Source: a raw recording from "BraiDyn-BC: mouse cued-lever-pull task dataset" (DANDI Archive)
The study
Water-restricted, head-fixed mice (25 in all) learned over 15 sessions to pull a lever with the right forelimb within 1 s of a tone and hold it for a water drop. Cortex-wide calcium was imaged during the task, at rest and, under anaesthesia, during sensory stimulation.

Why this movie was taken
It is one excerpt of many, not chosen for its content, from training day 11 (98 of 249 trials rewarded). Awake male VGluT1-Cre::Ai162, 190 days old; GCaMP6s in excitatory neurons reports population calcium, not single cells. Dorsal cortex through intact skull: olfactory bulbs top, visual cortex bottom, left hemisphere left. Left panel: blue-excited fluorescence, fixed contrast. Right: blue minus violet dF/F, against each pixel's 25th percentile in this clip, -5.9% (black) to +47.8% (white); some vessel signal remains. 0 to 59.4 s, 199 frames, 0.3 s each (9 raw frames averaged), so fast events blur. No scale. Tone with successful pull: 3.9, 12.4, 22.5, 48.9, 55.0 s; missed tone: 36.9 s; water: 4.4, 13.0, 23.1, 49.4, 55.5 s. Pulls and licks also occur between trials (e.g. 8.6-9.0, 28.7-29.2, 44.4-45.3 s). Body movement (2 s means, session average 1) is highest at 0-2, 30-32 and 56-58 s (4.0-4.6).

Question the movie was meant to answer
How, if at all, does activity across the dorsal cortex relate to tones, pulls, licking, water and body movement, and where?

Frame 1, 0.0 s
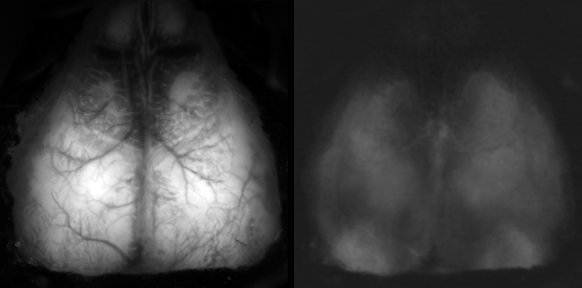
Excitatory neurons throughout the dorsal cortex of this awake mouse carry GCaMP6s, which brightens as calcium enters active cells. Each patch therefore reports the pooled activity of many cell bodies and their processes, probably weighted toward the upper layers, and smoothed over hundreds of milliseconds or more by the indicator's slow decay. Motor cortex lies behind the olfactory bulbs, somatosensory cortex behind and lateral to it, retrosplenial cortex along the midline and visual cortex at the back. From other work, the right forelimb is controlled mainly by left sensorimotor cortex, whereas licking, whisking and arousal engage both hemispheres. The recording asks whether tone, pull, lick and water each recruit particular areas, or whether general movement drives much of the cortex together.

No tone has sounded yet, but the animal is in one of its most active periods, and its cortex is already moderately active on both sides. Calcium is raised most in posterior visual cortex, somewhat more on the left, and more diffusely across frontal and sensorimotor cortex, while the medial strips and the cortex just in front of the visual patches stay lower. This fits a movement- or arousal-linked state, though one frame cannot show the cause. The faint midline streak follows the sagittal sinus, so it is probably residual blood signal.

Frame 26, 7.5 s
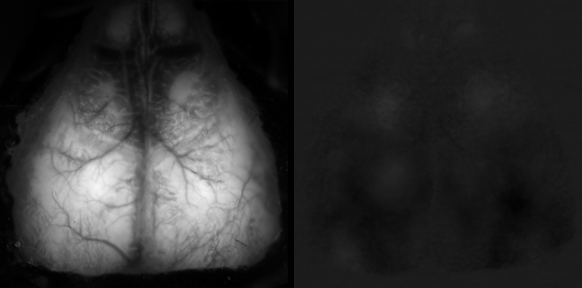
The cortex passes from a broad active state, through a rewarded trial, into quiet. Before the tone, the olfactory bulbs climb to a peak near 19% by 2.7-3.3 s, probably as mitral and tufted cells respond to sniffing or an odour, while paired parietal patches, probably trunk and limb somatosensory cortex, and posterolateral and visual cortex rise with them. Frontal cortex stays lower. By 3.6 s, still before the tone (3.9 s), all of these have begun to fall, so neither this pattern nor its decline is a response to the tone.

Frontal and sensorimotor cortex start rising on both sides at 4.2 s, with the pull and first licks and about when water arrives (4.4 s). They peak at 4.8 s and are still high at 5.1 s, while visual cortex and the bulbs keep fading. The near symmetry fits licking or general arousal better than right-forelimb control alone. By 7.5 s nearly all areas sit near or below baseline, lowest in right posterolateral cortex; faint frontal patches remain. The decline probably combines reduced firing with slow indicator decay.

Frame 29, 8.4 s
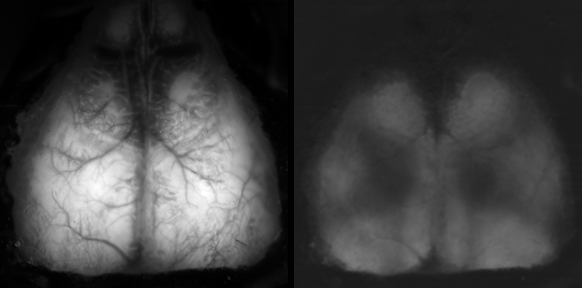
The cortex leaves quiet within about 0.3 s and becomes broadly active without a tone, just as the animal begins an uncued pull with licking (8.6-9.0 s). The first changes are local: at 7.8 s a patch of right lateral somatosensory cortex, probably whisker or face territory, brightens, and the faint paired frontal patches strengthen, the right slightly more, while most areas stay near baseline. Retrosplenial cortex rises faintly by 8.1 s, and by 8.4 s frontal motor, lateral, retrosplenial and visual cortex have risen together on both sides. The olfactory bulbs stay quiet, unlike in the earlier active period, and paired parietal patches, probably limb and trunk somatosensory cortex, lag behind.

The speed favours synchronous excitatory firing over slow blood-flow change. The symmetry suggests arousal or whole-body movement preparation more than a right-forelimb command, with visual cortex probably gain-modulated by state. The early frontal, lateral and retrosplenial rises precede the recorded pull by up to 0.8 s, but the 8.4 s frame may overlap its start, so cause and consequence stay unresolved.

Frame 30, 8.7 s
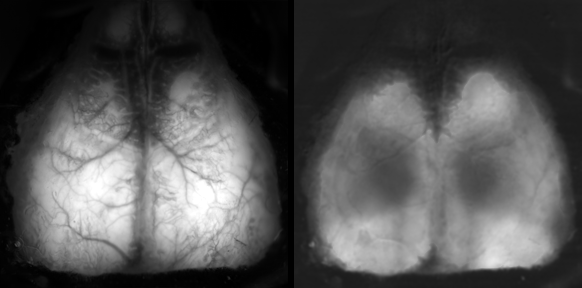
The cortex-wide activation grows steeply within one 0.3 s frame as the uncued pull and licking (8.6-9.0 s) get under way. Excitatory populations in visual cortex now show the largest rise, strongest in the right hemisphere toward its posterior edge, with frontal motor cortex next and lateral somatosensory and retrosplenial cortex also clearly up. The olfactory bulbs stay near baseline, so the surge is not uniform across the brain.

The paired parietal patches, probably limb and trunk somatosensory cortex, reach about 10% while visual and frontal cortex reach 24-36%, so they stand out as dim islands although they too are driven. Left sensorimotor cortex does not dominate, and its dim zone even extends forward toward probable forelimb territory. A right-forelimb command or its sensory feedback therefore cannot explain most of this signal, although a smaller limb response could be hidden in it. A shared arousal or movement-related drive, perhaps through acetylcholine, noradrenaline or thalamic input, is more likely. Because GCaMP6s lags firing, some of this rise may reflect spikes from before the pull.

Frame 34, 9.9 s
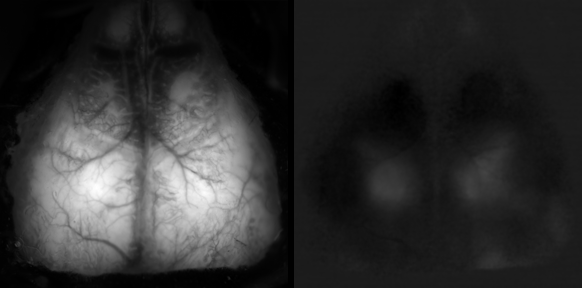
The excitatory populations that surged together with the uncued pull now switch off almost as quickly, leaving limb and trunk somatosensory cortex as the last active areas. Frontal and visual cortex lose much of their signal by 9.0 s, and by 9.9 s frontal motor cortex, darkest on the left, and lateral cortex lie below baseline. A small right posterior visual focus lingers. Such a rapid fall implies that firing dropped sharply; the undershoot may reflect suppression or incompletely corrected blood-volume change.

The paired parietal patches, dim islands at 8.7 s, hold roughly steady to 9.3 s and then fade slowly. They stand out mainly because their neighbours collapse. Their late activity, extending anterolaterally on the right, probably reflects limb or postural feedback, but its bilateral layout argues against right-forelimb input alone. Frontal-low, parietal-high activity also appeared at 3.6 s, so it may be a recurring state. The olfactory bulbs rise faintly and transiently, perhaps with sniffing; no water arrived.

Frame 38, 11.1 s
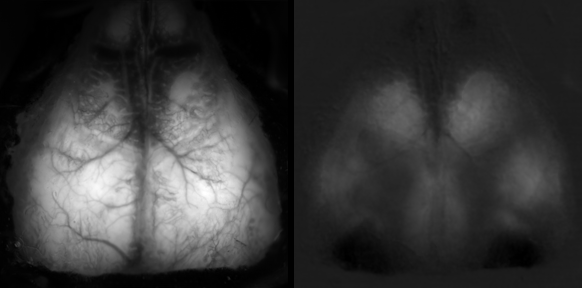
Excitatory populations reorganise into a second network about 1.3 s before the next tone, so the tone cannot be the trigger. The paired parietal patches fade while visual cortex begins falling below baseline at 10.2 s. By 10.5 s retrosplenial, medial frontal (probably secondary motor) and left lateral somatosensory cortex rise. Right lateral cortex joins at 10.8 s, and by 11.1 s frontal cortex on both sides and right lateral cortex, probably whisker territory, are the most active.

Visual cortex moves the opposite way, becoming the lowest area, and the olfactory bulbs stay quiet. This weakens a single cortex-wide arousal drive, since visual cortex led the 8.7 s surge. In other mouse work, whisker, motor and retrosplenial areas often co-activate, so whisking or an internally generated pattern is possible. Unlisted movement cannot be excluded. The visual dip may reflect reduced firing, perhaps through inhibition, or residual blood signal.

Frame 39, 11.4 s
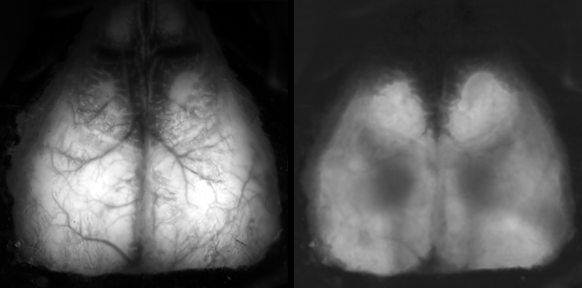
Excitatory populations across almost the whole dorsal cortex fire together within about 0.3 s, still a second before the tone, so neither tone nor reward can be the trigger. Frontal motor cortex, already active, climbs further to the highest level, while visual cortex swings from the lowest area to nearly as high. Lateral somatosensory and retrosplenial cortex rise too. So large a reversal points to synchronous spiking, perhaps a rebound from the visual dip, rather than slow blood-flow change.

The paired parietal patches again lag as dim islands and the olfactory bulbs stay quiet, as at 8.7 s, so this looks like a recurring cortical event. This time frontal and lateral areas led. I therefore soften the last note: the visual dip does not rule out a shared drive, which may recruit areas in sequence. Arousal or an unlisted movement could provide it; spontaneous or even abnormal synchrony, reported in some GCaMP6 lines, remains possible. The bilateral symmetry again argues against a purely right-forelimb command.

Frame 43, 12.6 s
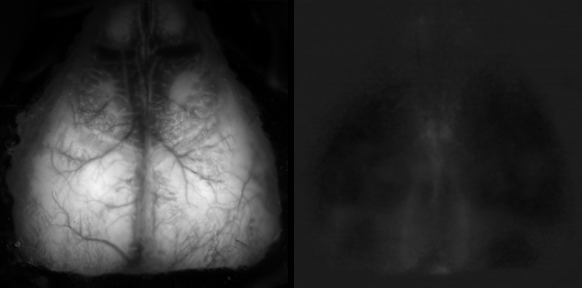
The excitatory populations hold their cortex-wide burst through 11.7 s, then fall silent together. Frontal and lateral cortex slip first, while visual cortex stays high on both sides. By 12.0 s most of the signal is gone everywhere, and by 12.3 s frontal, lateral and parietal cortex sit at or below baseline. So steep a fall, given the slow decay of GCaMP6s, means firing stopped abruptly, probably through inhibition or synaptic fatigue after synchronous discharge. Limb and trunk cortex does not outlast its neighbours as it did at 9.9 s, so that late parietal activity is not a fixed part of these events.

The tone sounds at 12.4 s, after the collapse, and so caused neither burst nor fall. At 12.6 s, as the successful pull itself begins, sensorimotor and visual cortex show no clear response. A small early signal could be hidden by the undershoot or by indicator lag, and auditory cortex lies mostly out of view. The faint midline brightening follows vessels and is probably blood signal.

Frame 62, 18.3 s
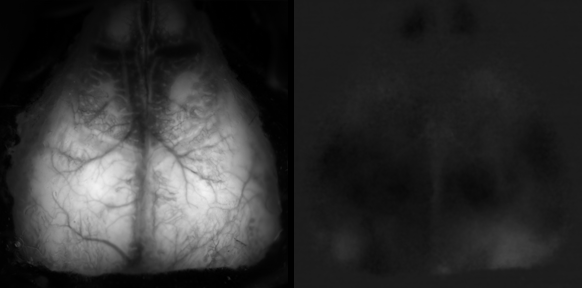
Excitatory populations show two clearly different patterns here. By 13.5 s, during the pull and licking that follow the tone, with water at 13.0 s, lateral frontal and sensorimotor cortex are active on both sides, including the paired limb and trunk patches, while medial frontal and posterolateral cortex stay low. By 14.4 s the frontal part has weakened, the parietal patches persist and visual cortex has joined; nearly all is quiet by 15.6 s. This sequence probably reflects licking, forelimb movement and body feedback, and its symmetry again favours bilateral actions over the right-limb command alone. Bright vessels at 13.5 s show some residual blood signal.

At 16.2 s a cortex-wide burst returns within one frame and holds through 16.5 s, strongest in right visual cortex (about 38%), with limb and trunk patches again as dim islands. It coincides with a brief uncued pull (16.2-16.4 s) without licking, tone or water, as the 8.7 s burst coincided with a pull. Reward is therefore unnecessary, but action cannot be excluded: the drive could produce the pull, or both could share a cause. By 17.4 s frontal and lateral cortex are below baseline. At 18.0 s paired posterior visual foci appear, larger on the right, and partly fade by 18.3 s while the olfactory bulbs dip.

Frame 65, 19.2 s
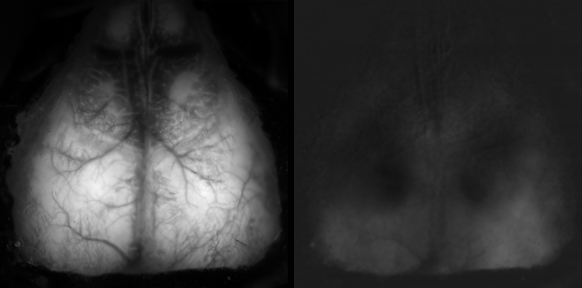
Excitatory populations across the dorsal cortex fire another brief, synchronous volley with no tone or water, but alongside a brief uncued pull listed at 18.5 s. From near baseline at 18.3 s, they peak within one frame at 18.6 s, lose roughly half the signal by 18.9 s and are mostly dim by 19.2 s. Because GCaMP6s itself decays slowly, most spiking had probably stopped soon after the peak. The pull time falls inside the still-quiet 18.3 s frame, but indicator lag leaves open whether cortex or limb moved first.

Right visual cortex reaches the top of the scale. The posterior foci present since 18.0 s were possibly a local lead-in, although they were already fading. Frontal cortex also peaks strongly but fades sooner, leaving weak visual and right posterolateral activity. Limb and trunk patches rise to about 13%, less than half the level of their neighbours, and the olfactory bulbs, low through the peak, only return toward baseline.

This repeat, 2.4 s after the last, strengthens a recurring event tied to small forelimb movements. Abnormal interictal-like synchrony in other GCaMP6 lines also exceeds 10% dF/F, but is usually weak in visual cortex and lacks obvious behaviour (PMC5604087), so it fits only in part.

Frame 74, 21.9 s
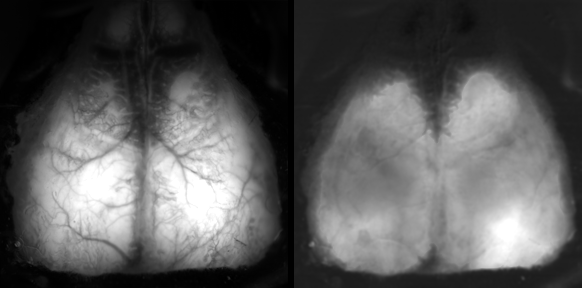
Excitatory populations across the dorsal cortex fall into a deep shared quiet, switch on a selective network, then fire another cortex-wide burst before the 22.5 s tone, so the tone cannot be its trigger. At 19.8 and 20.1 s nearly all areas lie below baseline, probably because firing is suppressed after the last volley, although blood signal may contribute.

At 20.4 s retrosplenial, medial frontal, lateral somatosensory and lateral visual patches rise on both sides while limb and trunk cortex stays low. The posterior part fades by 21.0 s, but frontal and lateral activity grows to 21.3 s as visual cortex dips below baseline. Frontal and lateral activity with a visual dip also immediately preceded the 11.4 s burst, so this may be a recurring route into a volley.

The burst is under way at 21.6 s and larger at 21.9 s, when right visual cortex saturates, so this volley builds across frames. Limb and trunk cortex is less active than its neighbours but still reaches about 22%, more than in any movement period so far. The olfactory bulbs stay low, perhaps through altered sniffing. Like the 11.4 s burst, this one has no listed pull or lick and body movement is very low, so neither is necessary for a volley; whisking, arousal and abnormal synchrony remain possible.

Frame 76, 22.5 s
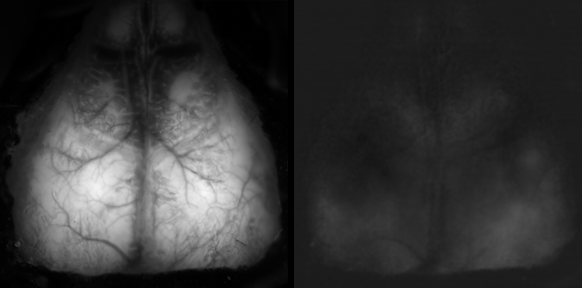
Excitatory populations end the volley almost everywhere within about 0.6 s. By 22.2 s the signal has roughly halved in frontal, retrosplenial and visual cortex, and by 22.5 s sensorimotor cortex sits at or slightly below baseline, lowest in left lateral and limb territory. As after earlier bursts, so quick a fall means firing largely stopped near the peak, probably through recruited inhibition or synaptic fatigue.

The decay is uneven. Right visual and posterolateral cortex, the most strongly driven, stay highest, with weaker activity on the left. A small right lateral somatosensory focus, probably whisker cortex, becomes distinct as its surroundings dim; it may reflect whisking or simply slower decay. The olfactory bulbs return toward baseline.

The collapse was well advanced before the tone at 22.5 s, so the tone did not cause it, and this frame shows no clear tone response. The left forelimb region is quiet although a successful pull is imminent, but indicator lag could hide early motor firing.

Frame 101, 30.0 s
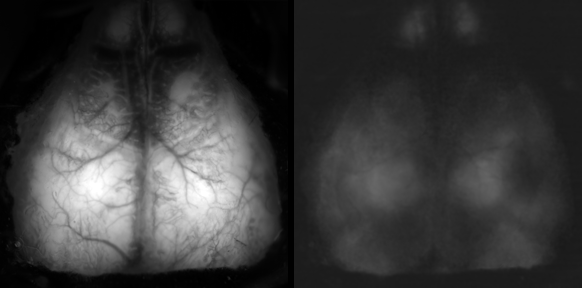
Excitatory populations repeat the rewarded-trial pattern, fire a posterior surge, fall into deep quiet, then re-engage the sensorimotor network around an uncued pull. At 23.7 s, during pulling and licking and after water (23.1 s), lateral frontal, sensorimotor and paired limb/trunk cortex are active on both sides while medial frontal and most visual cortex stay low, much as at 13.5 s. Activity then shifts backward, with the olfactory bulbs raised, and at 25.2 s visual and posterolateral cortex on both sides jump to about 30%, reaching into right lateral cortex. Frontal and limb/trunk cortex barely join, so this is a posterior event, not a cortex-wide volley. It follows the last pull (24.3 s) by 0.9 s, perhaps as movement- or whisking-linked modulation; some motion signal is mixed in.

By 26.4 s most cortex is below baseline. Retrosplenial cortex and a right visual patch recover first, at 27.9-28.2 s, while the bulbs remain low.

From 28.5 to 28.8 s, around the uncued pull and licks (28.7-29.2 s), frontal, sensorimotor and limb/trunk cortex rise bilaterally without tone or water, favouring movement or its feedback as the driver. Limb/trunk cortex leads at 30.0 s, with the bulbs raised, as body movement approaches a peak. Bright vessels at 23.7 and 28.8 s show residual blood or motion signal. The 8.7 s surge, with its dimmer limb patches, is thus not the only pattern a pull can accompany.

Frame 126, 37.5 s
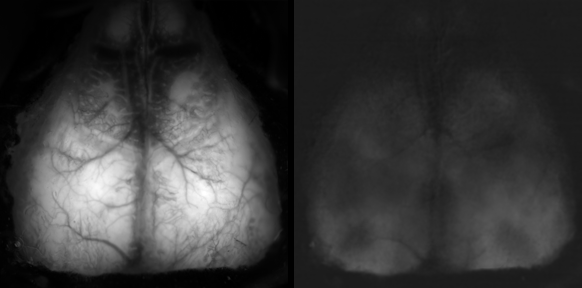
Excitatory populations in limb/trunk and neighbouring sensorimotor cortex stay active on both sides at 31.2 s, as do the olfactory bulbs, while body movement is near its peak. With no tone or water, this strengthens the link to movement and its feedback, with sniffing probably driving the bulbs. By 32.4 s most cortex is quiet.

Three cortex-wide volleys then follow. The first, at 32.7-33.0 s, coincides with an uncued pull (32.7-33.1 s) and a lick; frontal cortex reaches 24-30% and limb/trunk patches lag. Afterwards small paired medial parietal foci stand out against suppressed frontal cortex. The second, from 35.1 s, peaks at 35.4 s, strongest in visual cortex (about 33%), with no listed cue or pull and very low body movement. By 36.3-36.6 s the whole cortex is deeply below baseline, probably through suppressed firing plus some blood signal.

The third rises from that quiet within the 36.9 s frame, the same frame as the missed tone, holds through 37.2 s and is already decaying at 37.5 s. A tone-evoked response is possible, but it closely resembles the uncued volleys and no other tone has evoked one. Chance overlap is more likely, and a volley or the quiet before it may have blunted the response to the tone. Left forelimb cortex does not stand out.

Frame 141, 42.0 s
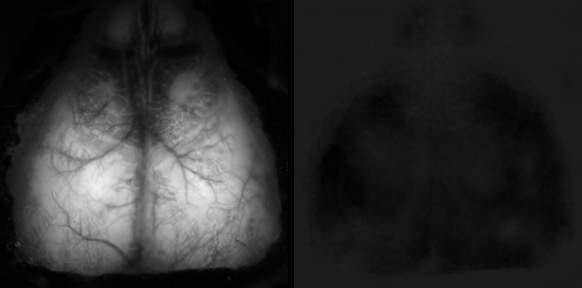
Excitatory populations alternate between deep shared quiet and cortex-wide volleys, with no tone or water, but each volley now coincides with a brief uncued pull (38.7 and 40.3 s) without licks. At 38.4 s nearly all cortex lies well below baseline, yet within the 38.7 s frame frontal, lateral, retrosplenial and visual cortex are active together, stronger on the left. By 39.6 s the signal has collapsed, leaving faint posterior activity. A larger volley begins at 40.2 s and peaks at 40.5 s, strongest in visual cortex of both hemispheres, so the earlier right bias is not fixed. Limb and trunk cortex reaches about 14 and 18%, below its neighbours but no less than during movement at 31.2 s, and the olfactory bulbs take little part.

Peaks since 35.4 s fall 1.5-1.8 s apart, including the one at the missed tone, which suggests a rhythmic cortical state rather than separate external triggers. Body movement is very low overall, so gross movement is not the driver. The pulls may be small forelimb movements produced by the volley, or volley and pull may share an arousal or motor drive; order cannot be read at this rate.

By 41.4 and 42.0 s cortex is quiet again, frontal then lateral areas lowest, probably from post-burst inhibition or synaptic fatigue, plus some blood signal.

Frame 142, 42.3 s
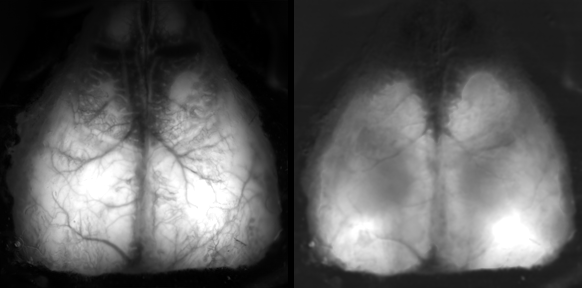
Excitatory populations leap from deep shared quiet to one of the strongest volleys so far within a single 0.3 s frame, with no tone or water, just after a brief uncued pull listed at 42.2 s. The blue-excited fluorescence itself brightens, and the speed fits near-synchronous spiking far better than blood-volume change. Right posterolateral visual cortex exceeds the top of the scale, with its left counterpart close behind. At 42.0 s that right-hand site was only slightly less suppressed than its surroundings, so it is weak evidence for an initiation site, and frame averaging hides the order of spread.

Frontal, lateral and retrosplenial cortex join on both sides. Limb and trunk patches, plus smaller patches farther forward that are probably forelimb territory, look dim beside their neighbours but reach 17-22%, more than limb/trunk cortex showed during strong movement at 31.2 s, so they are substantially recruited. The olfactory bulbs stay low. Coming about 1.8 s after the 40.5 s volley, at the same spacing as the last few, this favours a recurrent cortical event over reward drive. Its tie to small pulls suggests that volley and forelimb movement share a trigger or that one drives the other; arousal and abnormal synchrony remain possible.

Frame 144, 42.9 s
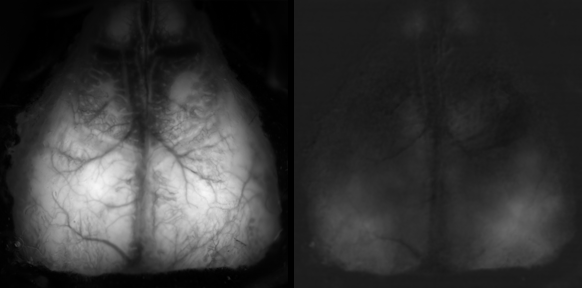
Excitatory populations across the dorsal cortex stop firing together almost as abruptly as they started. By 42.6 s the signal has roughly halved in frontal, lateral, retrosplenial and visual cortex, and by 42.9 s frontal and sensorimotor cortex are near baseline, with right lateral frontal cortex slightly below it. Since GCaMP6s decays slowly, little spiking probably followed the peak, consistent with recruited inhibition or synaptic fatigue.

The shutdown is uneven. Visual and posterolateral cortex stay raised on both sides, more on the right, where activity reaches forward toward lateral somatosensory cortex. Their higher peak explains part of this, but frontal cortex loses a larger share of its own peak, so it is probably more strongly suppressed or posterior firing lasts longer. Limb and trunk cortex does not outlast its neighbours, which argues against late limb feedback from the brief 42.2 s pull. The olfactory bulbs rise faintly as cortex falls, perhaps with sniffing. No tone, water or further pull accompanies the fall.

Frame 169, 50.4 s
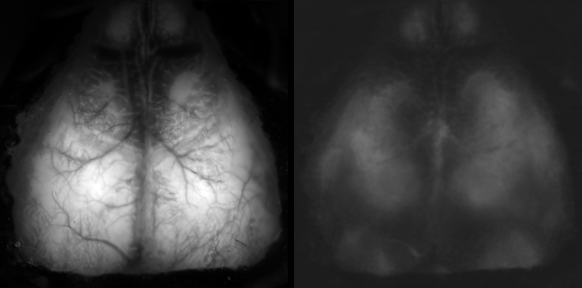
Excitatory populations run the same sensorimotor sequence with and without the task. At 44.1 s cortex is deeply suppressed, frontal areas most; a left parietal patch, probably limb cortex, is least dark. In the 44.4 s frame, as the uncued pull and licking (44.4-45.3 s) begin, this left limb territory rises first, to about 8% against 4% on the right. That brief lead fits control or feedback of the right forelimb, and the right side catches up within 0.3-0.6 s. By 45.3 s lateral frontal, somatosensory and paired limb/trunk cortex are strongly active while medial frontal and visual cortex stay low, as at 13.5 and 23.7 s. Without tone or water, this favours the actions and their feedback as drivers. By 46.8 s frontal cortex is low, limb/trunk activity persists, and a right posterolateral focus and the bulbs are up, perhaps with whisking and sniffing.

After quiet at 48.0 s, frontal and lateral cortex rise diffusely at 49.2 s, around the pull and water, with conspicuous vessels warning of blood or motion signal. The limb/trunk pattern is back by 49.8 s and present at 50.4 s, during a second pull and more licking, bilateral and weaker than at 45.3 s, so reward adds no obvious extra activity.

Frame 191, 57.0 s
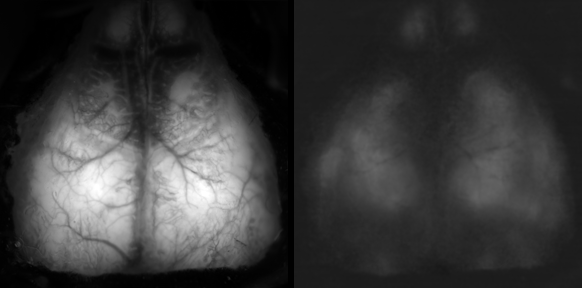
Excitatory populations wind down after one rewarded trial, go quiet, and re-engage nearly the same network in the next. The limb/trunk pattern fades by 51.6 s while the olfactory bulbs strengthen, staying high at 52.5 s when cortex is almost silent. The bulbs thus run independently of cortex, probably following sniffing.

Weak frontal, lateral and lateral visual activity appears at 53.7 s. At 54.0-54.3 s right lateral somatosensory and right frontal cortex stand out, and at 54.9 s the activity has moved to left lateral somatosensory cortex, probably right whisker or face territory, with paired frontal foci and a right visual patch. The right-sided focus precedes the 55.0 s tone, so such local events need no tone; whisking is possible. The 54.9 s frame overlaps the tone and precedes the pull (55.2 s), so pull preparation or a tone-linked contribution cannot be excluded on the left.

Frontal and limb/trunk cortex start rising at 55.2 s, with the pull and licks and before water (55.5 s). By 55.8 s frontal, somatosensory and limb/trunk cortex are active on both sides, and they largely persist at 57.0 s during high body movement, favouring action and feedback over a brief reward response. The midline streak at 50.4 and 55.8 s follows the sinus, so it is probably blood or motion signal.

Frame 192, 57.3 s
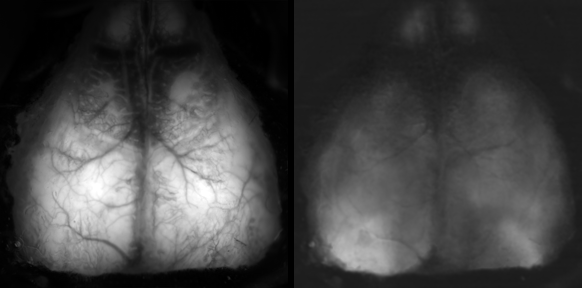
Excitatory populations in visual cortex switch on within one 0.3 s frame, far more on the left than the right, about 1.8 s after water, just after pulling and licking stop (56.8 s) and during high body movement. Left visual and posterolateral cortex climb from near baseline to become the most active areas (about 30%), with a smaller right posterolateral focus. Retrosplenial cortex rises modestly on both sides, while limb/trunk cortex gains slightly and frontal cortex barely changes, so the earlier sensorimotor pattern persists but loses its outline against the posterior signal.

The speed favours synchronous firing, although sharpened vessel edges suggest some motion signal. The left bias shows that right visual cortex is not the only possible leading site. The olfactory bulbs stay raised, unlike in most volleys, and the pattern recalls the posterior surge at 25.2 s, which also came soon after pulling ended, with the bulbs raised and frontal cortex little involved. It could therefore be movement- or arousal-driven visual modulation, or the start of another volley.

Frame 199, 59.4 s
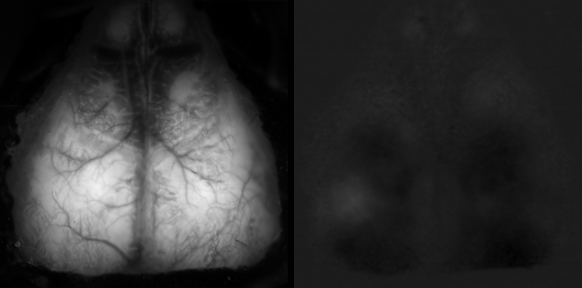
Excitatory populations in visual cortex fire in brief, repeated episodes during high body movement, then nearly all of the cortex goes quiet. Left visual activity fades through 57.9 s while the paired limb/trunk patches stand out again, so the sensorimotor pattern was masked at 57.3 s rather than lost. At 58.2 s visual cortex rises a second time, now on both sides, with the olfactory bulbs still strong. Frontal cortex never surges with it, so 57.3 s was not the start of a cortex-wide volley, and movement- or arousal-linked visual modulation is more likely. It therefore does not count against volleys avoiding peak movement.

Most cortex is near baseline by 58.8 s and below it by 59.1 s, while the bulbs stay raised until 58.8 s and then fade, probably with sniffing. At 59.4 s a left posterolateral focus, probably whisker or neighbouring association cortex, brightens alone while limb/trunk and visual areas stay suppressed. Whisking or a local spontaneous event could cause it, but the clip ends before showing whether it spreads.

